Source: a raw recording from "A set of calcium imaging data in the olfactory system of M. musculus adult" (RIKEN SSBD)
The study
In vivo two-photon GCaMP imaging of the adult mouse olfactory system (sensory neuron cell bodies, their axon terminals in glomeruli, mitral/tufted cells), comparing activity during nasal airflow and during odors at several dilutions. Most recordings are narrow strips scanned at about 28 Hz to follow single sniff cycles.

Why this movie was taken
One odor trial of many, not chosen for what it shows. Living, tracheotomized mouse; olfactory bulb mitral/tufted cells with GCaMP3 (brighter when calcium rises), probably dendrites in glomeruli (inferred). Odor: ethyl hexanoate 1:100 (inferred from the label) for 12 s; onset about 55 s, so end about 67 s, inferred, not recorded. Artificial sniffing, one cycle per 0.6 s (inferred). Both panels show the same 322 x 24 µm strip, 0.66 µm per pixel. Top: fluorescence, gray. Bottom: dF/F against the mean of 48-53 s, blurred 4 µm: black no change, red +30%, yellow +80%, white +150% or more, blue -25%, cyan -50%. 285 frames, 0.098 s apart, each a mean of 3 scans; 48.0-75.9 s of an 81 s recording. Detector offset not subtracted; no motion or bleaching correction. No structures are labelled.

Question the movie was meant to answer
Does mitral/tufted cell calcium change around the odor period and with the sniff cycle, and if so when, where and in which direction?

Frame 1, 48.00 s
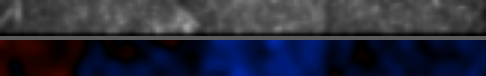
The strip probably crosses several glomeruli in the mouse olfactory bulb, where mitral and tufted cells spread their apical dendritic tufts to receive input. Sensory neurons expressing the same odorant receptor converge on a glomerulus and release glutamate there, so tufts sharing it tend to be driven together, while periglomerular and short-axon cells inhibit them. Depolarization and spikes let calcium into the dendrites and GCaMP3 brightens; its slow kinetics smooth this over hundreds of milliseconds. Because sensory neurons also respond to airflow, each artificial sniff, about 0.6 s, can drive the network without odor. The trial asks what ethyl hexanoate, expected near 55 s, adds to or takes from that rhythm.

Now, before odor, the tufts already show resting fluorescence as fine, mottled neuropil, and their calcium is uneven relative to the baseline mean. A central territory about 75-80 µm wide, the size of a glomerulus, sits roughly 10% below its own mean, with edges matching borders in the raw fluorescence. Tissue at one end is slightly above its mean, and the rest is within about 5% of it. The central tufts are probably in a trough between sniff-driven rises, with neighbours less deeply in theirs, but one frame cannot separate that from slow drift or noise.

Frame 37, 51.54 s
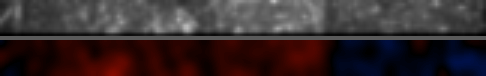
Before the expected odor, a sniff-like rhythm already runs through most of these glomerular tufts. Central calcium rises and falls about every 0.6 s, peaking near 48.4, 49.0, 49.7, 50.3, 50.8 and 51.4 s, with swings of roughly 5-10% around its mean. The tufts around the bright patch and those beyond the sharp border rise nearly in phase with it. By 51.54 s central and bright-patch tufts are only about 5-7% above their means, while the neighbour beyond the border, whose latest rise was weak, is slightly below its own.

The trough explanation therefore gains support: the central dip, about 13% below the mean at 48.1 s, returns each cycle, though not always as deep. Airflow probably drives it; in other work about half of glomeruli respond to airflow alone [PMC13116878], and traces of room odor could contribute. Tufts on the far side of the bright patch hardly follow the beat, and this difference begins at a slanted edge. Such selectivity between neighbours fits glomerulus-specific input better than uniform drift or shared movement. Cycle-to-cycle differences in strength probably reflect varying sensory drive and local inhibition.

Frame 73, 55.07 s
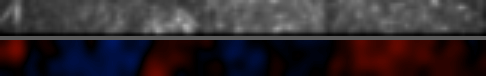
No odor response is recognizable yet: through the expected onset, the glomerular tufts keep their sniff-like rhythm, with cycles of unequal strength. Central and bright-patch tufts peak together near 52.0, 52.6, 53.2, 53.8, 54.4 and 55.0 s, rising by about 5-20 points from each trough. The territory beyond the sharp border swings most. It peaks about 14% above its mean at 52.62 s, then sinks through the next expected beat to about 15% below at 53.50 s, before rejoining the others at 53.8 s. Its current elevation, about 7%, is within that range, so it cannot be credited to ethyl hexanoate, which may not have reached the epithelium.

The territories mostly move in step, as one inhalation driving several groups of sensory axons would predict, while the skipped beat shows that one glomerulus can briefly depart from it. Weaker drive or local inhibition could cause that; in other work, gap junctions and glutamate spillover also couple mitral cells of one glomerulus. The tissue's small sideways jitter follows a different rhythm, about 1.4 cycles per second, so sideways movement does not explain the beat. Sniff-linked depth movement is harder to exclude, though the nearly steady tufts past the slanted edge make it less likely.

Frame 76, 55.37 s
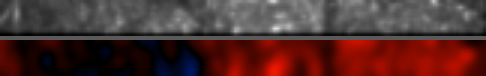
Tufts in the central territory and beyond the sharp border have abruptly taken up calcium together, the first plausible ethyl hexanoate response. Both lose calcium until 55.27 s, an expected trough of the resting rhythm, when the central tufts sit about 7% below their mean and the neighbour is near baseline. Within the next 0.1 s they reach about 15% and 18% above, with central hot spots near 25%. The level barely exceeds the earlier 14% peak, but the step, about 20 points in 0.1 s, is roughly twice the fastest rise seen before.

So steep a rise through a slow indicator suggests a synchronous volley, probably sensory axons releasing glutamate as the first odor-laden inhalation arrives; it begins just where the next sniff-driven upstroke was due. Bright puncta within the central neuropil brighten most, perhaps dendritic branches receiving especially strong input or calcium entry. The tufts on the bright-patch side remain within a few percent of baseline, so the drive is selective or reaches them later. An unusually strong airflow-driven burst or a depth shift remains possible until the rise persists or recurs.

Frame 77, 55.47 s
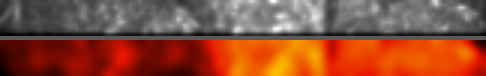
The excitation is growing and spreading: tufts on the bright-patch side now take up calcium too, about 0.1 s after the other two territories. The central tufts climb to about 50% above their mean, locally near 65%, and those beyond the sharp border to about 40%, locally nearly 50%. The late side rises less, mostly 10-20%, with one spot near 30%. The selectivity in my last note was therefore partly a difference in timing, and now looks more like a ranking of strength and delay, though a weaker rise also becomes visible later.

Glomeruli in other work respond to an odor at different latencies after inhalation, differences already present in the glutamate they receive [PMC8059884]. Weaker receptor affinity, or excitation relayed between glomeruli, could explain the lag here, though out-of-focus fluorescence may add to the small rise. The dark gap at the sharp border rises less than the tissue beside it and the puncta keep their places, so a depth shift is less likely. Whether odor or an unusually strong airflow volley drives this still depends on persistence.

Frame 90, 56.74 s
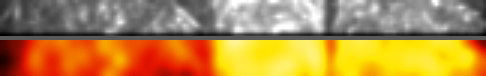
The excitation has lasted for about two sniff cycles, far above the pre-odor swings, so ethyl hexanoate is now a much better explanation than one strong airflow volley. Calcium in the central tufts rises and falls with the probable sniff rhythm: it reaches about 73% above its mean at 55.56 s, dips to 47% at 55.86 s, climbs to about 113%, locally near 130%, at 56.15 s, dips to 68% near 56.5 s and recovers to 95%. With the low at 55.27 s, the troughs are about 0.6 s apart, the same spacing as before odor. Each inhalation probably renews sensory glutamate release, then calcium clearance and perhaps inhibition lower it.

Tufts beyond the sharp border follow in step and build from about 59% to 82-84%, as if successive volleys sum. On the bright-patch side, tufts beside the central territory keep the same beat at lower strength, peaking near 29%, 42% and nearly 40%. Those farther away reach 55% by 55.66 s, with a hot spot near 80%, then sag to 30% by 56.5 s and partly rebound, perhaps through adaptation or lateral inhibition. My ranking underrated their first response, which was mainly late. Their different course argues against a uniform depth shift.

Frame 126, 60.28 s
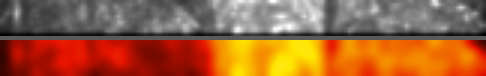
The odor-driven rhythm persists while its peaks shrink, each territory at its own pace, with ethyl hexanoate presumably still present. Successive central peaks ease from about 95% above the mean to 88% and then 76% by 57.92 s, then hold near 75%, with troughs about 35 points lower. Peaks beyond the sharp border decline more steadily, from about 85% to just over 60%. Beats remain about 0.6 s apart, so this is cycle-to-cycle adaptation. Receptor desensitization probably weakens each volley; in other work, habituation to prolonged odor arose mainly in the sensory neurons and not at their synapses [PMC4585128]. Bleaching alone would not produce such unequal losses.

On the bright-patch side, the farther tufts fall to about 30%, then surge to about 66%, locally near 90%, at 58.61 s and drop to 20-30% from 59.2 s. Tufts bordering the central territory show only their ordinary beat of about 33% then, easing from 40% peaks to 25-30%. The surge stops abruptly at the slanted edge, so this side, which I treated as one unit, probably holds at least two. Fluctuating drive or brief disinhibition could cause it.

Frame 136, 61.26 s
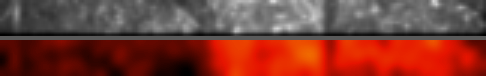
The odor-driven tufts now swing through a clear sniff-like cycle in all three territories, so the dim current state is probably a trough rather than the end of the response. Central calcium falls from about 78% above its mean at 60.38 s to 40% at 60.67 s, regains 73% by 60.97 s, then drops to about 36%. Tufts beyond the sharp border follow in step, between about 58% and 32%. Rise and fall each take about 0.3 s, so the indicator still resolves single volleys: sensory glutamate lifts calcium, then clearance, indicator decay and perhaps inhibition lower it.

Because the central peak recovers almost fully, adaptation there has nearly levelled off, and each inhalation still recruits strong input. On the bright-patch side, tufts beside the central territory rise from about 7% to 29% at 60.97 s, while those farther away change less. These bordering tufts kept only their ordinary beat during the 58.6 s surge, which strengthens the case for two units. Depth movement linked to sniffing could contribute to the shared swings, though the farther tufts' weaker modulation makes it unlikely to be the whole cause.

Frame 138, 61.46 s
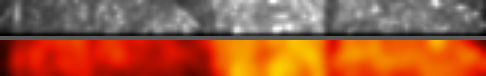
A new excitatory volley recruits all three glomerular territories, confirming that the last state was a trough and not the end of the odor response. Central calcium recovers from about 36% to 41% above its mean, then jumps to 60%, locally 70%, by 61.46 s. Tufts beyond the sharp border climb from about 31% to 50%. Sensory axons probably released glutamate nearly synchronously, renewing excitation before the indicator had fallen to baseline. Any lead by the central glomerulus is too small to judge at this sampling.

The bright-patch side responds more strongly than in the last cycle. Its farther tufts rise from about 10% to 30%, locally near 40%; those bordering the central territory reach about 22%, much as they had at this point of the previous cycle. The farther unit is therefore recruited variably from sniff to sniff, while the bordering unit keeps a small, regular response. This trough followed the previous one by about 0.6 s, so the beat stays regular, as repeated airflow pulses would make it. Shared depth movement could add to the synchrony but would not change one unit's share.

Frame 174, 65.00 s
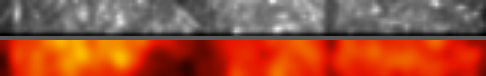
The tufts farther from the central territory on the bright-patch side have burst back into activity, so I was wrong to rank this unit as simply weak. Their calcium varies between about 15% and 40% above its mean until 64.2 s, then climbs within 0.4 s to 70%, locally near 90%, at 64.60 s, and is still about 52% at 65.00 s. The climb begins at 64.31 s, while the other territories are in a trough. Bordering tufts keep their ordinary beat, between about 2-10% and 23-30%, across the slanted edge.

This repeats the 58.6 s surge and strongly supports two units, probably separate glomeruli. A burst confined to one side and starting off the shared beat is hard to explain by odor supply or depth shift. Disinhibition, intrinsic tufted-cell bursting or slowly changing sensory drive are likelier; in other work, tufted cells of one glomerulus showed little synaptic excitation of each other [PMC8664379]. Central peaks meanwhile ease from about 71% to 55-63%, and those beyond the border hold at 50-55%, so adaptation is slow. The present dimness there, about 36-38%, is only the upstroke from another trough.

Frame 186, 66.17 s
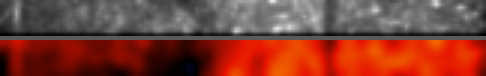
The farther bright-patch tufts are ending their burst while the central glomerulus and its neighbour beyond the sharp border still follow the odor rhythm. All territories surge at 65.19 s, when the farther tufts reach about 59% above their mean, locally near 75%. They fall to about 35% by 65.49 s, only hold there through the next surge at 65.78 s, and drop to about 14% by 66.17 s. The bordering tufts do rise then, to about 21%, before returning to near baseline. The burst therefore spans about two sniffs and ends before the presumed odor offset, fitting a slow change in excitability or drive, perhaps tuft depolarization ended by potassium currents or periglomerular inhibition.

Central calcium peaks near 63% and 58% at the two surges, with about 55% beyond the border, and both return to about 27-31% between them. Their response is therefore nearly steady. The 0.6 s spacing fits sniff-locked sensory input. The fall of about 30 points in 0.3 s shows that GCaMP3 still follows single cycles; sniff-linked depth movement may add to it, though the farther tufts' muted second surge argues against movement alone.

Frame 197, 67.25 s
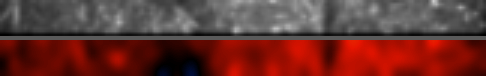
The odor-driven rhythm continues in the central glomerulus and its neighbour beyond the sharp border, but the latest sniff leaves less calcium behind. Both surge at 66.37 s, to about 56% and 53% above their means, much as before, and again near 67.0 s, to only 49% and 44%. The trough at 66.67 s, near 25%, is little lower than those of the preceding seconds; the present level, about 20-23%, is slightly lower and may still be falling. A smaller volley would follow if odor were leaving the epithelium, but it begins just before the presumed 67 s offset, so adaptation, inhibition or an earlier offset remain possible.

Tufts bordering the central territory join both surges, at about 24% and 17%, then return to near baseline. The farther tufts do not resume their burst: they rise modestly to about 25% at 66.47 and 67.06 s, each time about 0.1 s after the others, and dip only by 66.86 s. Weaker or relayed excitation could cause that lag. It argues against shared depth movement as the whole explanation.

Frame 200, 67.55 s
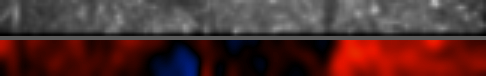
The central glomerulus is losing its odor-driven excitation while its neighbour beyond the sharp border stays active, so the two have uncoupled. Central calcium falls from about 20% above its mean to 12% within 0.1 s, then to baseline by 67.55 s, the first full return since odor onset. No trough forms there. The neighbour dips to 20%, regains about 25%, locally above 30%, at 67.45 s and still holds 22%.

The timing fits odor withdrawal near the presumed 67 s offset, but withdrawal alone does not explain the split. The neighbour's small rise comes when the next sniff-driven volley was nearly due, so it may be a last weak response by a receptor sensitive to residual odor or airflow, or simply slower decay. Tufts bordering the central territory drop about 5% below their mean, locally 10%, and pause there at the same moment, so this is not yet clear inhibition. The farther tufts stay modestly elevated, about 10%, so uniform depth movement is unlikely. The next volley, due near 68.1 s, will test whether the central response has ended.

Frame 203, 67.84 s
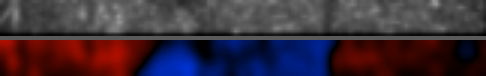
The odor-driven rhythm has failed to renew: the beat due near 67.55 s brings no rise in the central glomerulus, so its excitatory response has probably ended. Central calcium slides from baseline to about 9% below its mean. Any airflow-driven surge there is now too small to see.

The neighbour beyond the sharp border falls steadily from about 22% to 6%, with its far end near baseline. Its late activity was therefore brief, a weak last volley or delayed decay.

Falling below the mean implies less calcium than the resting activity maintained, probably through reduced sensory release, afterhyperpolarization or lingering periglomerular inhibition. The bordering tufts go lowest, about 14% below, locally near 20%. Bleaching may contribute, but pre-odor troughs were as deep, so suppression must last beyond a beat to be convincing. The farther bright-patch tufts instead climb from about 7% to 14%, perhaps through a last delayed excitation or disinhibition. The opposite directions argue against uniform depth movement.

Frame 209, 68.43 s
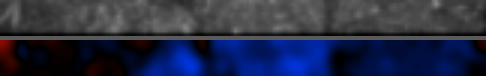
The odor excitation has now drained from every territory, leaving only a weak sniff-like wave. The bordering tufts rise from about 15% to 8% below their mean at 68.14 s, just when a beat was due, then fall back to 14% below. Central and far-border tufts show little more than a pause. If artificial sniffing continues, airflow alone still moves some of these tufts a little, while those strongly excited by odor hardly respond, perhaps because they or their sensory axons are still suppressed.

The farther bright-patch tufts decline steadily from about 14% above their mean to baseline by 68.43 s. Their rise in my last note was therefore brief, and lasting disinhibition is unlikely. The tufts beyond the sharp border hover near baseline, then slip about 6% below it, a small step that needs to persist.

Central calcium sinks a little further, to about 13% below. Suppression that outlasts a sniff fits reduced sensory glutamate release, lingering periglomerular inhibition or afterhyperpolarization. Bleaching could lower the floor but is too gradual to explain these sub-second falls.

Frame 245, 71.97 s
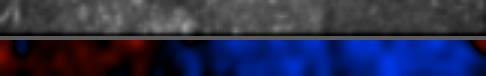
The glomeruli have settled into different post-odor states, with the sniff-like rhythm still running beneath them. The bordering tufts peak about every 0.6 s, near 68.8, 69.4, 70.0, 70.6, 71.2 and 71.8 s, with swings of 10-15 points, close to their pre-odor strength. Central and far-border tufts, which odor drove hardest, swing by only about 3-7 points, roughly half as much as before odor. Airflow therefore probably still reaches the epithelium, but those glomeruli now respond less to it.

Suppression is strongest beyond the sharp border. The small drop at 68.43 s deepens to about 15% below the mean by 70.3 s, then stays 11-18% below. Central calcium remains 8-14% below without clear recovery. The bordering tufts climb from about 10% below to around their mean, while the farther tufts stay between baseline and 8% above, without a clear beat.

Suppression lasting over four seconds is too long for a brief afterhyperpolarization alone. Adapted sensory axons, sustained inhibition or reduced resting firing are likelier; in other work, suppressed mitral/tufted calcium nearly always accompanied less glutamate input [PMC8059884]. Bleaching alone cannot explain one territory's recovery beside another's decline.

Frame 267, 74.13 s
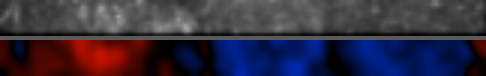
The farther bright-patch tufts have started taking up calcium again about seven seconds after the presumed odor offset, while the others keep only their weak sniff-like beat. They slip to about 4% below their mean near 73.1 s, recover by 73.6 s, then rise to about 14%, locally 20-25%, at 74.13 s, strongest around their own bright puncta. This is the unit that burst during odor, so those bursts may have been partly intrinsic. In other work, external tufted cells burst spontaneously and strongly drive periglomerular cells [PMC8664379]. This rise is much smaller than those bursts, though about twice the unit's resting swings, so it still needs to persist.

The bordering tufts peak at 72.46, 73.05, about 73.6 and 74.13 s, an unbroken 0.6 s series, although each peak is lower, from about 6% above the mean to just below it. Tufts beyond the sharp border peak at nearly the same times. Airflow probably still drives these sensory axons weakly. Central calcium stays about 6-13% below its mean and tufts beyond the border recover slightly, to about 9% below at the latest peak, which makes continuous bleaching a poorer explanation for their deficit.

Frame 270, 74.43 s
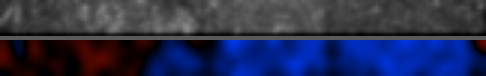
The farther bright-patch tufts lose most of their new calcium within 0.3 s, so the late rise was brief and gives little support for the self-sustained external tufted cell burst I suggested. They fall steadily from about 14% above their mean to 4%, with the strongest remnant still around their bright puncta. A short, weak volley followed by calcium clearance, or a spontaneous fluctuation, is likelier.

The other territories decline too. The bordering tufts go from near baseline to about 10% below their mean, tufts beyond the sharp border from about 9% to 16% below, and central calcium from 11% to about 14% below. The first two had just peaked together at 74.13 s, on the 0.6 s beat, so this is most simply the downstroke of another weak airflow-driven cycle; it is no larger than earlier ones. The lingering suppression therefore has not deepened: the lows match previous troughs. Renewed common inhibition is not needed, though a sniff-linked depth movement remains possible. If the beat continues, the territories should rebound together near 74.7 s.

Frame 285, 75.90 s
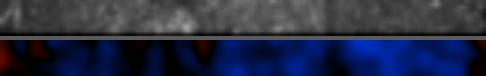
The tufts rebound together on schedule, so the weak sniff-like rhythm continues on top of the lingering post-odor suppression. The bordering tufts return to about 3% below their mean by 74.72 s, fall to 13% below at 75.11 and 75.70 s, and recover at 75.41 and 75.90 s. Tufts beyond the sharp border follow, between about 17% and 10% below, and central tufts less strongly. The 0.6 s spacing matches the cycles seen before and during odor, which fits airflow weakly driving sensory axons and confirms that 74.43 s lay on such a downstroke. The tissue's sideways jitter follows another rhythm, about 2.6 cycles per second after odor, so breathing or pulse movement is a poor explanation; a depth movement tied to sniffing itself is not excluded.

The farther tufts lose their remaining elevation and slip 3-5% below their mean without following the beat, ending their late activity. Central calcium stays about 9% low nearly nine seconds after presumed offset, probably from reduced resting drive or persistent inhibition, with some bleaching or drift possible.

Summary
Mitral and tufted cells spread dendritic tufts in glomeruli, where sensory axons excite them and local interneurons inhibit them; GCaMP3 reports the resulting calcium. Before odor, calcium already rises and falls about every 0.6 s, by 5-15% around the mean, in the central tufts, those beyond the sharp border and those bordering the centre on the bright-patch side; the farther bright-patch tufts hardly follow. At 55.37 s, on a due upstroke, the first two territories take up calcium abruptly, and the bright-patch side follows within about 0.1 s. The central tufts peak at about 113% (56.15 s) and those beyond the border at about 85%. The beat continues, enlarged, while peaks adapt to about 50-60%, probably because each inhalation renews glutamate release. The farther bright-patch unit bursts around 58.6 and 64.4-65.4 s, while the bordering one keeps a small regular beat. Excitation collapses between about 67.1 and 68.4 s, the central territory first. Calcium then stays about 10-15% below the mean in the central tufts and, later, beyond the border until 75.90 s, with a weak beat persisting.

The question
Largely answered. Calcium changes around the inferred odor period: it rises in all territories from 55.37-55.47 s, most in the central tufts and beyond the border, and falls after about 67 s, below baseline in some. A 0.6 s rhythm, matching the inferred sniff period, is present before, during and after odor. Odor roughly triples it in the central tufts and doubles it beyond the border. Afterwards it drops to less than half its pre-odor size in both, but stays nearly normal in the bordering tufts. Three repeat trials show the same pattern. Sideways tissue jitter has other frequencies. Locking to sniffing is still inferred, because no airflow trace is shown and sniff-linked depth movement could contribute. Without a blank, odor specificity is not established.

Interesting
1. The farther bright-patch tufts burst over about two sniffs, starting while the others are in a trough (64.31 s). This could be intrinsic tufted-cell bursting, changing sensory drive or disinhibition. I am confident of the independence, but not of the mechanism; in repeat trials slow surges occur at varying times. Glutamate imaging in the same tufts, or tuft recordings during blockade of sensory input, would test the origin.

2. After odor, resting calcium and the no-odor beat are both reduced in the two strongly driven territories. Adapted sensory axons or lasting inhibition could explain this. Confidence is moderate to high that it is not mainly bleaching, since resting fluorescence recovers between repeat trials. Imaging sensory terminals and local GABA receptor blockade would separate the causes.

3. The central territory falls before its neighbour beyond the border, which shows a small shoulder near 67.45 s, as in the repeats; at onset the bright-patch side lags by at most about 0.1 s. Receptor affinity or relayed excitation could explain these differences. Confidence is moderate for offset and low for onset, where weaker rises also look later. The original 28 Hz scans and several dilutions would test it.

